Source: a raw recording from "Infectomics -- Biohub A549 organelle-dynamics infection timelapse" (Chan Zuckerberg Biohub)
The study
The archive films live A549 human lung adenocarcinoma cells carrying fluorescent organelle reporters, in 3D over time on a combined label-free and light-sheet microscope (Mantis), either uninfected or infected with Zika or dengue virus. With this marker, the listed conditions are dengue virus at MOI 5 (well B4) and uninfected control (well C3), nine fields each.

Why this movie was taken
It is one uninfected control field (no virus or vehicle added), for comparison with the dengue fields. Top panel: fluorescence, green = H2B (nucleus), magenta = CAAX (plasma membrane). Bottom panel: label-free phase of the same field, one plane. No channel reports infection. 44 frames, 27.9 min apart, from 4.5 to 24.5 h after the other wells of the plate were infected (taking the archive's 'hours post perturbation' as the first frame); 0.201 µm per pixel. Fluorescence is a projection that may not span the cells' whole depth, shown with gamma 0.7 and fixed contrast; the brightest parts can saturate. Bleaching, drift and focus are not corrected. Fields of one well can overlap. The recording was not chosen for what it shows and may be uneventful.

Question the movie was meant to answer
How do the nuclei, plasma membranes and overall shape and behaviour of uninfected A549 cells look over about 20 h, as a baseline for infected wells?

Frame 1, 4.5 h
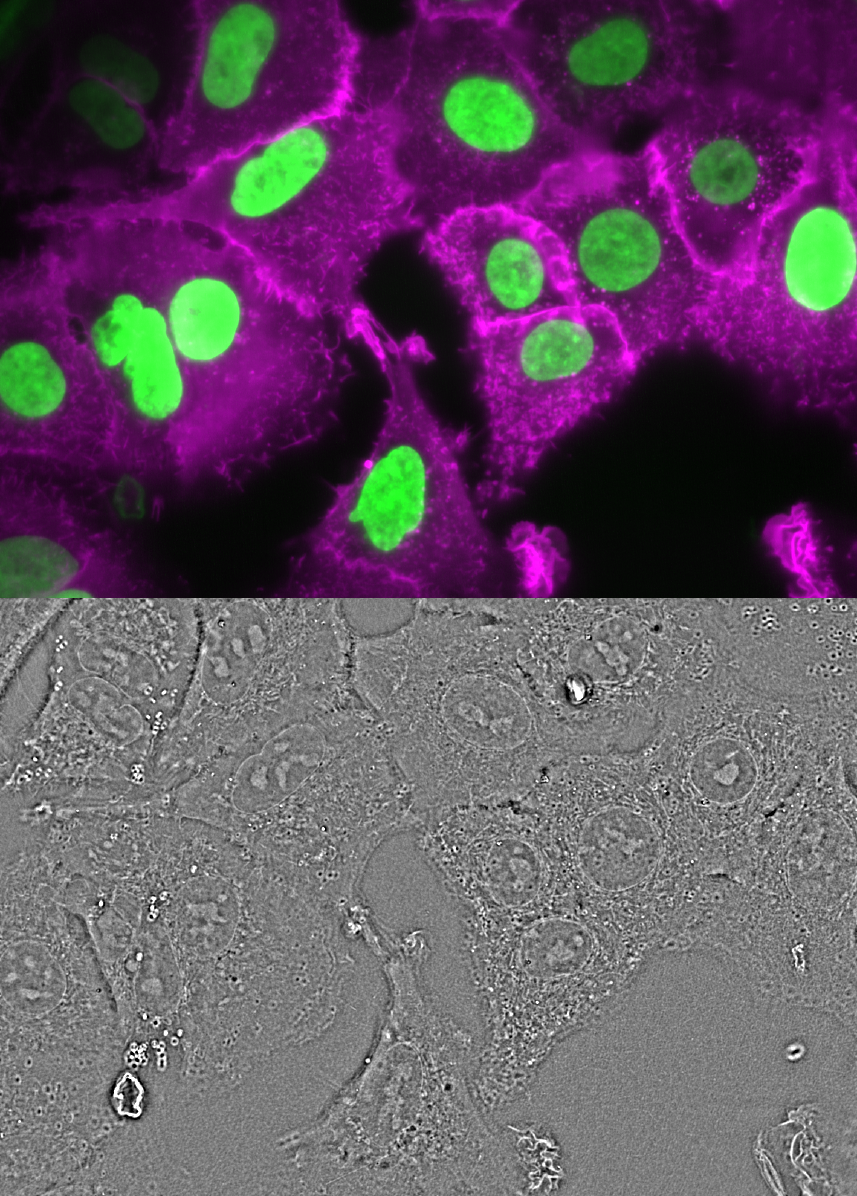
These A549 cells, a line from a human lung adenocarcinoma, are spread as a patchy epithelial sheet, and in this uninfected well they set the baseline for judging dengue-infected cells. H2B is built into nucleosomes, so it reports chromatin and would reveal mitosis or nuclear collapse; CAAX, a lipid-anchoring motif, tethers its fluorophore to the inner face of the plasma membrane. In other live imaging A549 cells divided about every 21 h (PMC4964947), so some divisions are likely over 20 h, along with crawling into free space.

For now every clearly visible nucleus is in interphase: H2B fills smooth ovals, and phase shows nucleoli inside intact outlines, with no condensed chromosomes. H2B brightness varies widely, probably reflecting reporter expression more than DNA content. One cell beside the gap has a notched nucleus, and a strongly lobed nucleus lies against a round one at the left; such irregularity is common in cancer lines, though overlapping cells could contribute.

CAAX brightens where neighbours meet, probably because membranes stack or ruffle there, and marks short surface protrusions, probably microvilli or filopodia. The notched cell extends a narrow process with a ruffled tip toward the sheet; one frame cannot tell advance from retraction. Two compact cells share a straight border and may be recent sisters. Crumpled membrane in the open area could be the ruffles of cells at the field edge or remnants of lost ones; one frame cannot decide.

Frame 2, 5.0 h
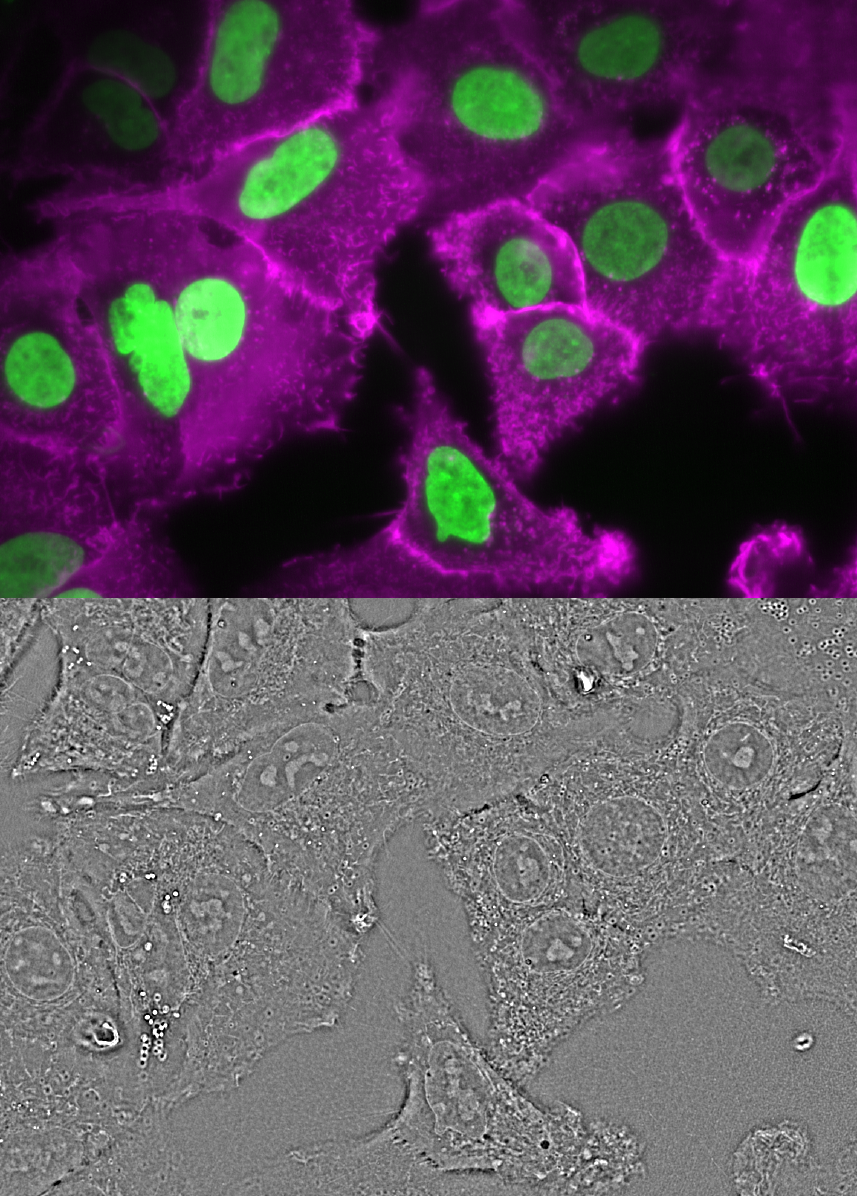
The notched cell has crawled, and its direction answers the question left open earlier: the process toward the left-hand sheet was retracting. The nucleus moved about 12 µm toward the compact pair in 28 minutes, well beyond the small shift shared by its neighbours. The process has shortened to a stub, with thin strands still reaching the sheet edge, probably retraction fibres held by old adhesions. On the opposite side the cell now spreads a ruffled, CAAX-rich lobe, probably an actin-driven front, while actomyosin pulls in the rear. Its nucleus changed outline as it moved but stays in interphase, so this irregularity is no sign of death.

The cell now meets the tapered tip of the lower compact cell, which has drawn back slightly; the pair keeps its shared border. The crumpled membrane in the open area behaves like living ruffles: the right-hand piece has opened into a curved rim around granular cytoplasm.

The cell beside the upper compact cell is probably in prophase. Its large round nucleus has lost the nucleoli that phase showed at 4.5 h and its H2B has become finely mottled, while the nuclear outline is still intact.

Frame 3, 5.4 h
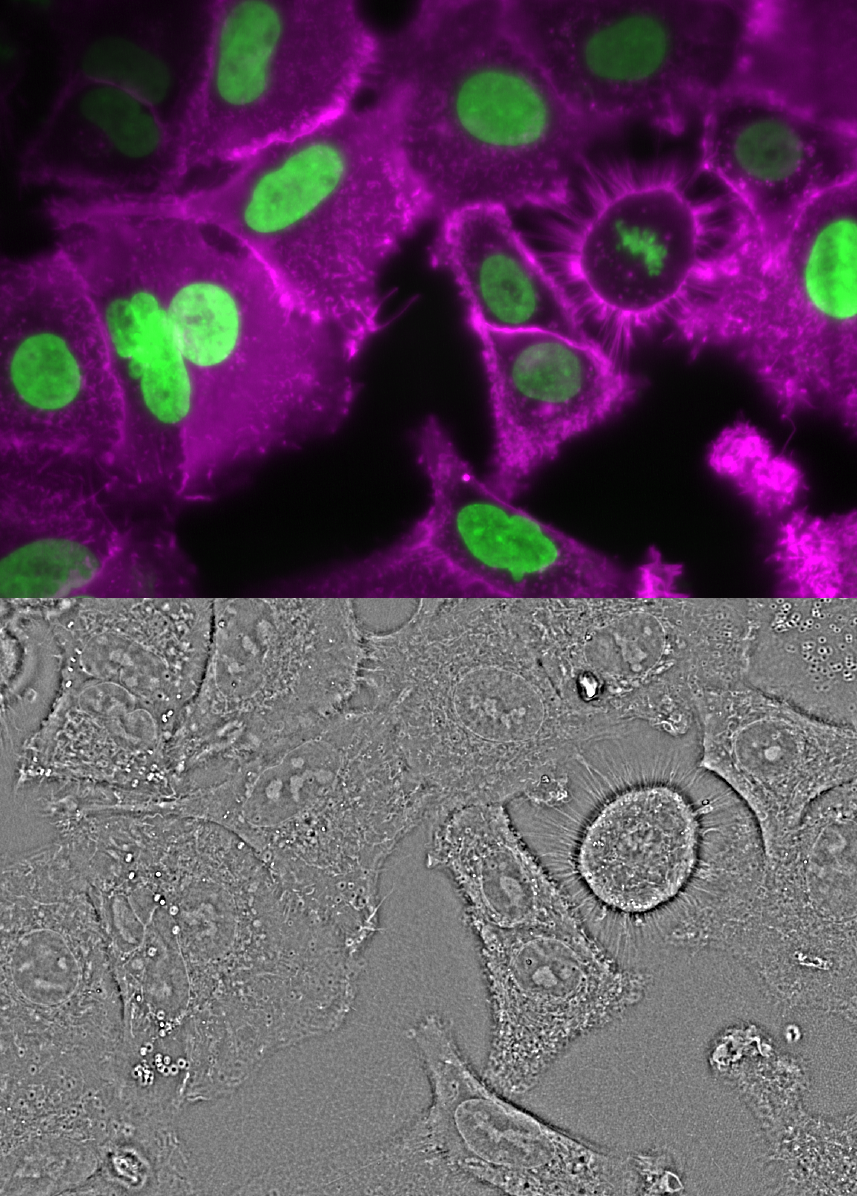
The cell beside the compact pair has passed from prophase into full mitosis. In under 28 minutes its flat nucleus has given way to condensed chromosomes in a ragged bar, and phase no longer shows a nuclear outline, so the envelope has broken down. The unevenness suggests late prometaphase, with spindle microtubules still aligning chromosomes.

The cell has also rounded to about 20 µm across, probably as adhesions disassemble and cortical actomyosin tension works with osmotic pressure. CAAX-lined retraction fibres radiate from it, marking its former footprint and probably anchoring it for respreading. Its withdrawal frees the flank of the upper compact cell, which has narrowed.

The notched cell has moved about 10 µm farther from the left-hand sheet, its nucleus turning along its new axis. The ruffles at the lower right now join granular cytoplasm, supporting a living cell there.

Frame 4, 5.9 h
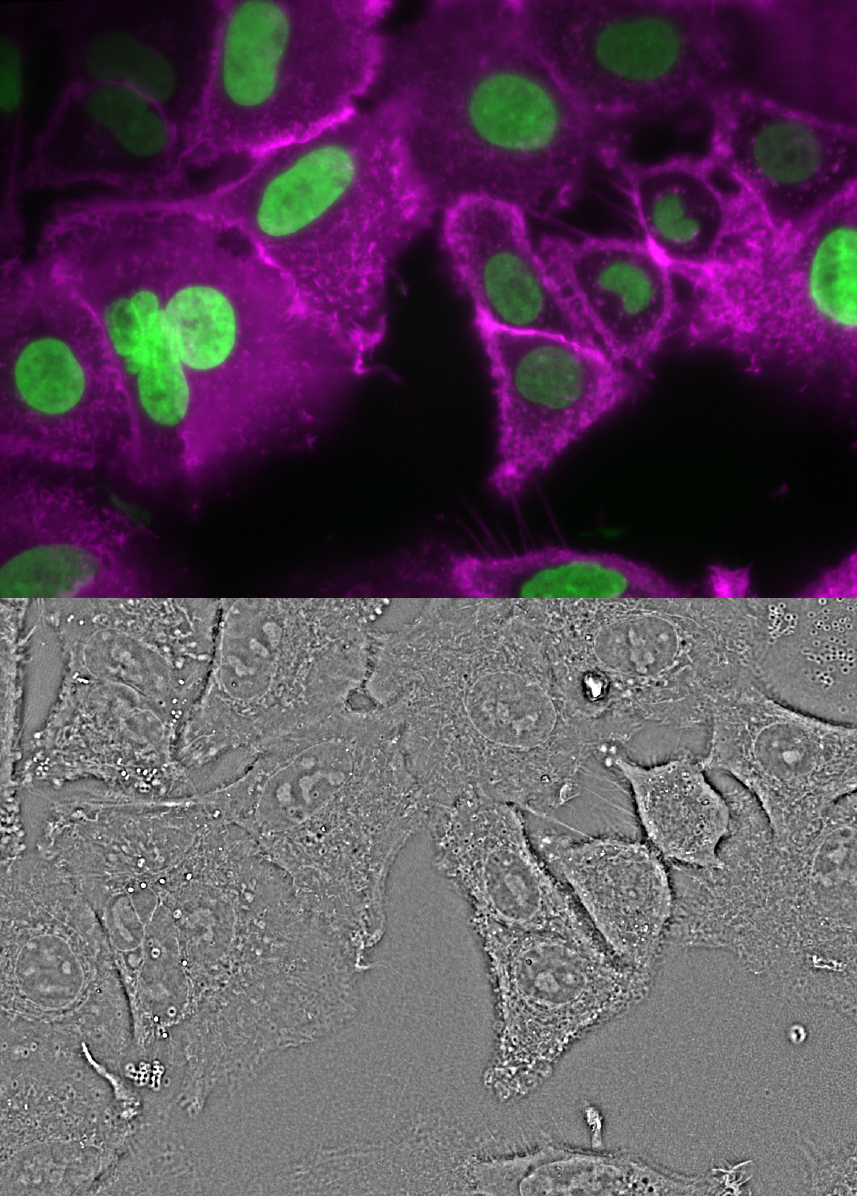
The mitotic cell has segregated its chromosomes and split into two daughters within one 28-minute interval. The sisters lie on an axis across the former chromosome bar, as expected if the spindle pulled chromatids perpendicular to it. Each holds a compact, C-shaped H2B mass whose hollow faces away from its sister, typical of late telophase: the chromatin curves around the old spindle pole and is starting to decondense. Envelopes are probably re-forming, although phase shows no clear nucleoli yet.

CAAX is brightest where the daughters meet, consistent with a closed furrow and probably a midbody; abscission cannot be judged. The daughters are already angular, and one has spread back against the compact pair, while retraction fibres still cross vacated ground.

The notched cell has moved about 15 µm farther and lost its broad contact with the lower compact cell, leaving thin, taut fibres between them. The ruffled cell at the lower right has largely withdrawn from view, so its protrusions were motile.

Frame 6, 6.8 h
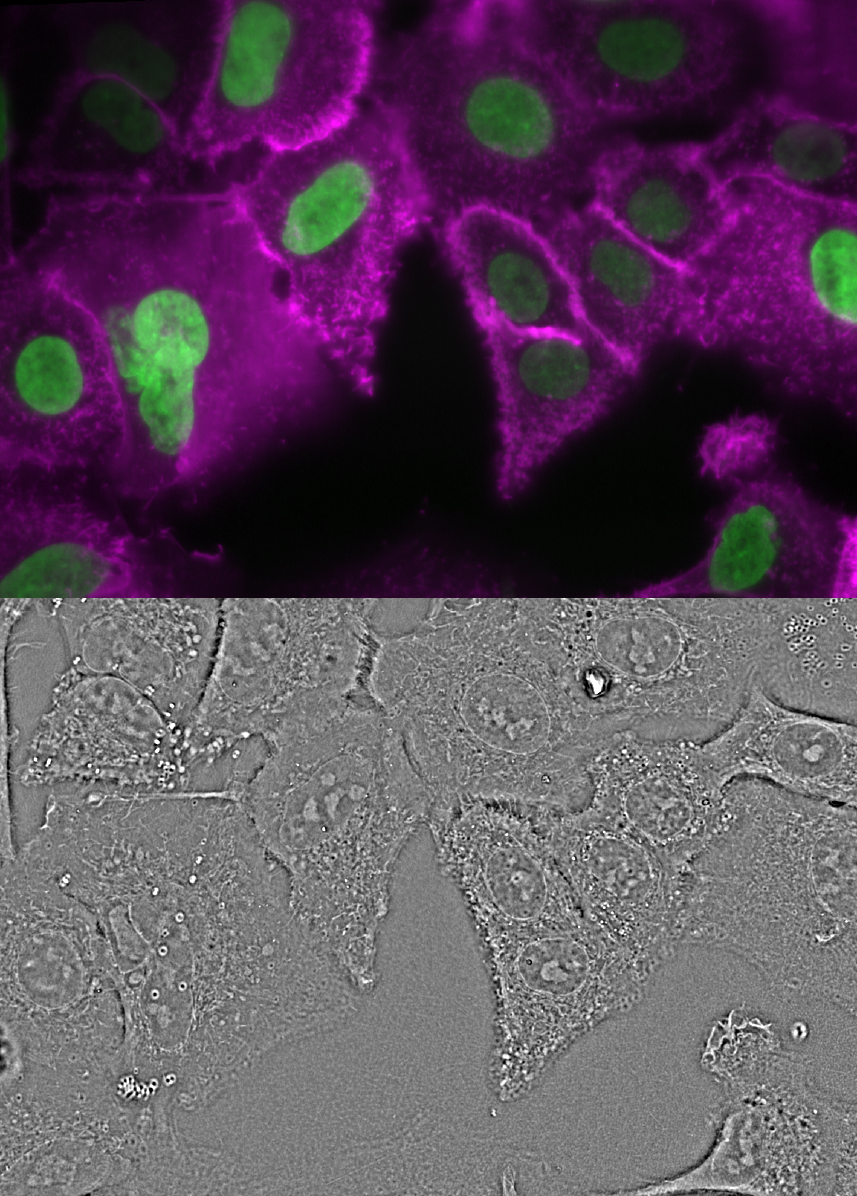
The two daughters have returned to interphase and rejoined the sheet. By 6.4 h their C-shaped chromatin had already opened toward ovals, and now phase shows nucleoli inside clear outlines, so the envelopes have re-formed and ribosomal gene transcription has probably resumed. Their H2B is dimmer for two reasons. Decondensing chromatin has spread over a larger, flatter nucleus, about 70 to 105 µm² in the lower daughter, and neighbours that did not divide have also lost about 40% of their H2B signal since 5.9 h, probably by bleaching. The sisters have flattened over the ground they vacated, closing the gaps beside the compact pair. CAAX draws a straight border between them, much like the pair's own, which supports my guess that those two are also sisters.

The notched cell has sped up, its nucleus travelling about 35 µm in 56 minutes and then turning toward the sheet. Its fibres to the lower compact cell were down to one at 6.4 h and are now gone, so release of the rear may have helped. The ruffled patch lies just ahead of it; some ruffles I assigned to another cell may be its own front.

The round nucleus at the left has slid further over the lobed one, so overlap explains part of that tangled shape.

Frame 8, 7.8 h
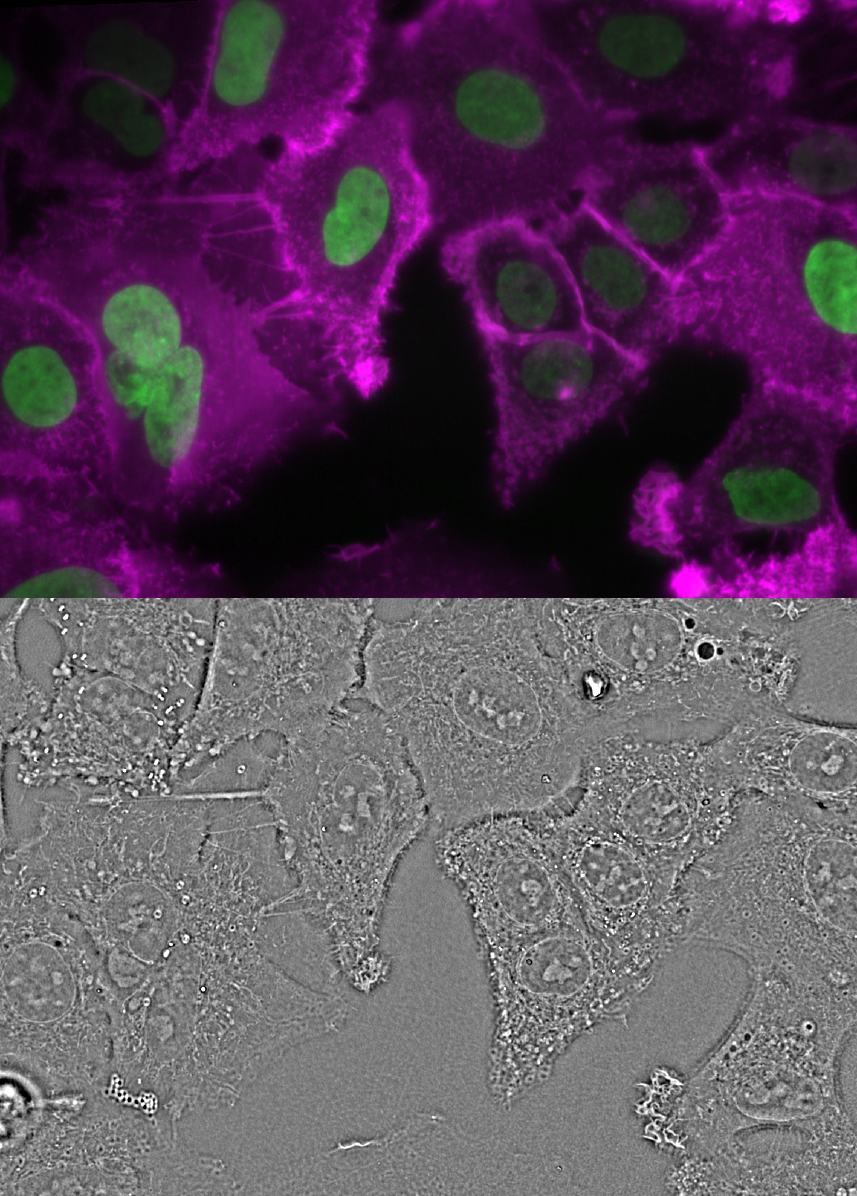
The notched cell has rejoined the sheet. By 7.3 h its nucleus had moved roughly 8 µm toward the large cell at the right, trailing taut CAAX-lined fibres; by 7.8 h its broad front met that neighbour along a CAAX-marked border, and the nucleus had turned crosswise and moved about 6 µm. Both steps are well below the 13–20 µm per interval just before, so the cell had probably slowed as it approached, before the broad border formed; contact alone need not explain it. A ruffled tuft now sits on its flank and looks continuous with it, supporting the idea that these ruffles are its own. A larger CAAX-rich patch beneath it, across a dark gap, probably belongs to a second cell entering the field.

The bright-nucleus cell on the far side of the gap is letting go of its left-hand neighbour: its edge drew back, leaving retraction fibres, its nucleus turned upright, and its tip gained a ruffled, CAAX-rich knob.

The tangled nuclei have shifted into at least three bodies with no clear CAAX border between them; a round nucleus overlying a deeply lobed one still fits, and a multinucleated cell is possible. The daughters keep their straight border, and no new mitosis appears.

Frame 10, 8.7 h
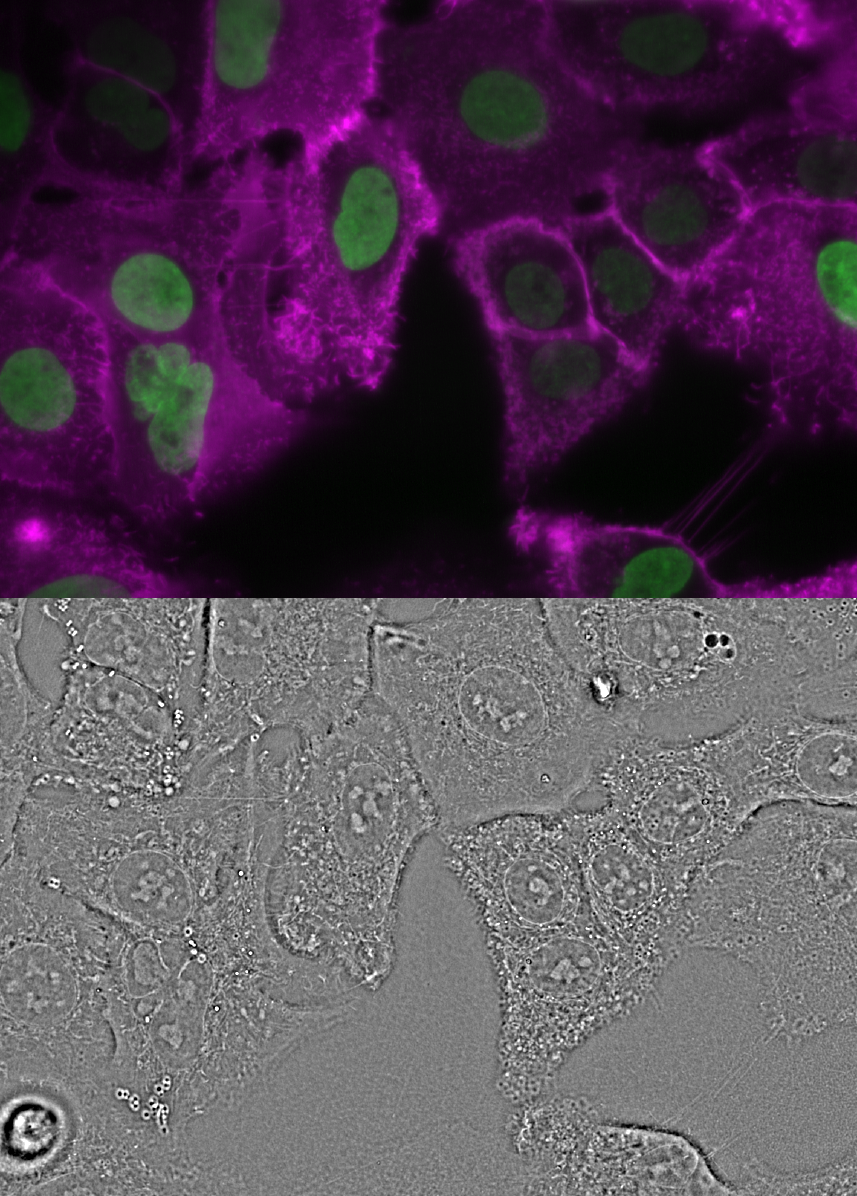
The notched cell's reunion with the sheet was brief: it has let go of the large cell at the right and headed back toward the compact group. By 8.2 h its nucleus had turned upright and its body narrowed to a taut tail still attached to that neighbour. By 8.7 h only fine CAAX-lined retraction fibres crossed the gap, while a ruffled front had reached the tip of the lower compact cell. The nucleus covered nearly 30 µm in 56 minutes. Breaking away soon after contact fits contact inhibition of locomotion, in which Rac-driven protrusion shifts away from the touched side (PMC4761371), though random repolarization could look the same.

The bright-nucleus cell across the gap was not leaving its left-hand neighbour for good. Its knob has dispersed, and a broad ruffled lobe now extends back toward, perhaps over, that neighbour.

The round nucleus has separated from the lobed one, and phase shows a faint boundary between them, making two overlapping cells likelier than one multinucleated cell, although the lobed nucleus remains abnormal. No mitosis is visible.

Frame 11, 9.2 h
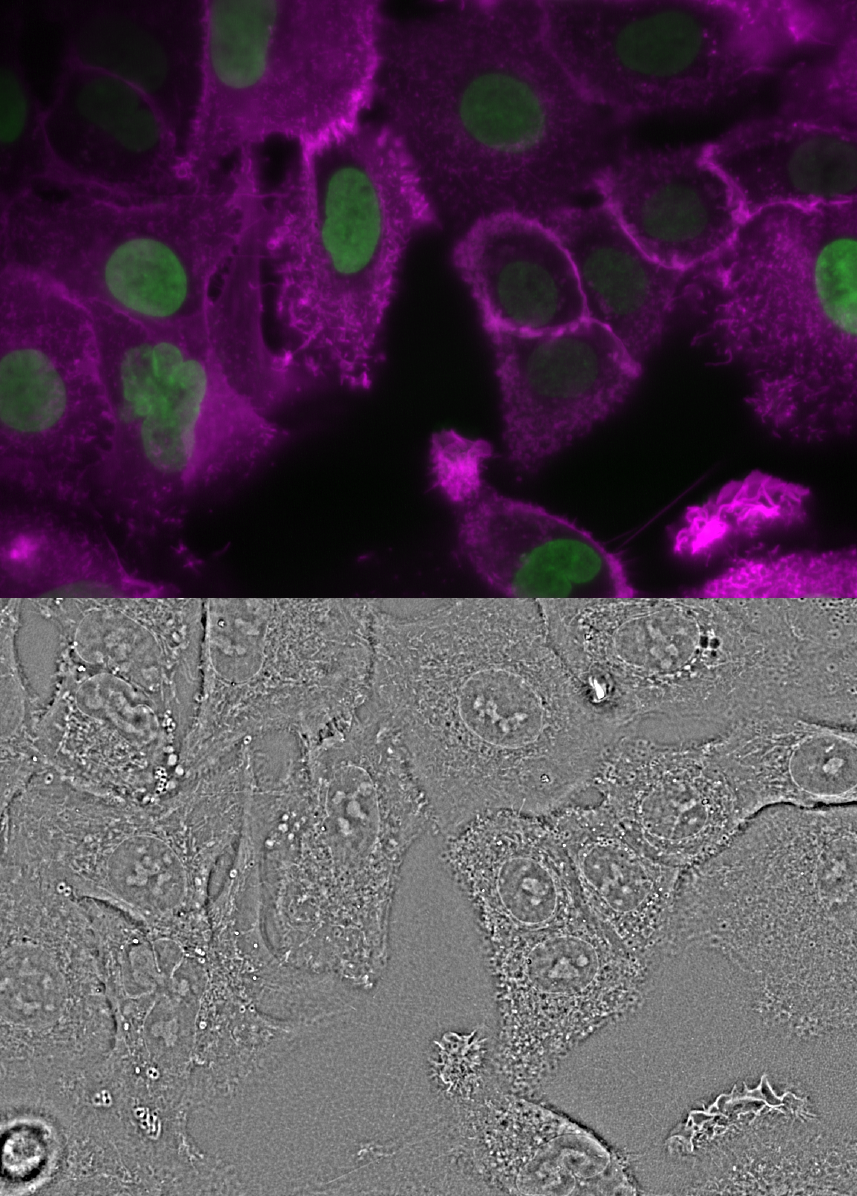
The notched cell keeps migrating away from the large cell at the right. Its nucleus has travelled roughly 20 µm in 28 minutes, and most of the retraction fibres behind it have gone, leaving one or two faint strands, so the old adhesions are probably giving way. Its front has slipped past the tip of the lower compact cell into open ground, where it has gathered into a compact, CAAX-rich tuft of folded membrane. The same cell has carried such tufts at its leading side since 7.8 h, so these ruffles are its own. This is probably actin-driven ruffling, though CAAX brightness here reflects stacked membrane rather than protrusion strength.

Behind it, a second cell is pushing into the space it left: an intensely ruffled sheet about 20 µm wide now stands in the gap, with granular cytoplasm close behind. It is probably the CAAX-rich neighbour that lay beneath the notched cell at 7.8 h.

The bright-nucleus cell across the gap has pulled back much of its ruffled lobe, so that extension was exploratory. No mitosis is visible.

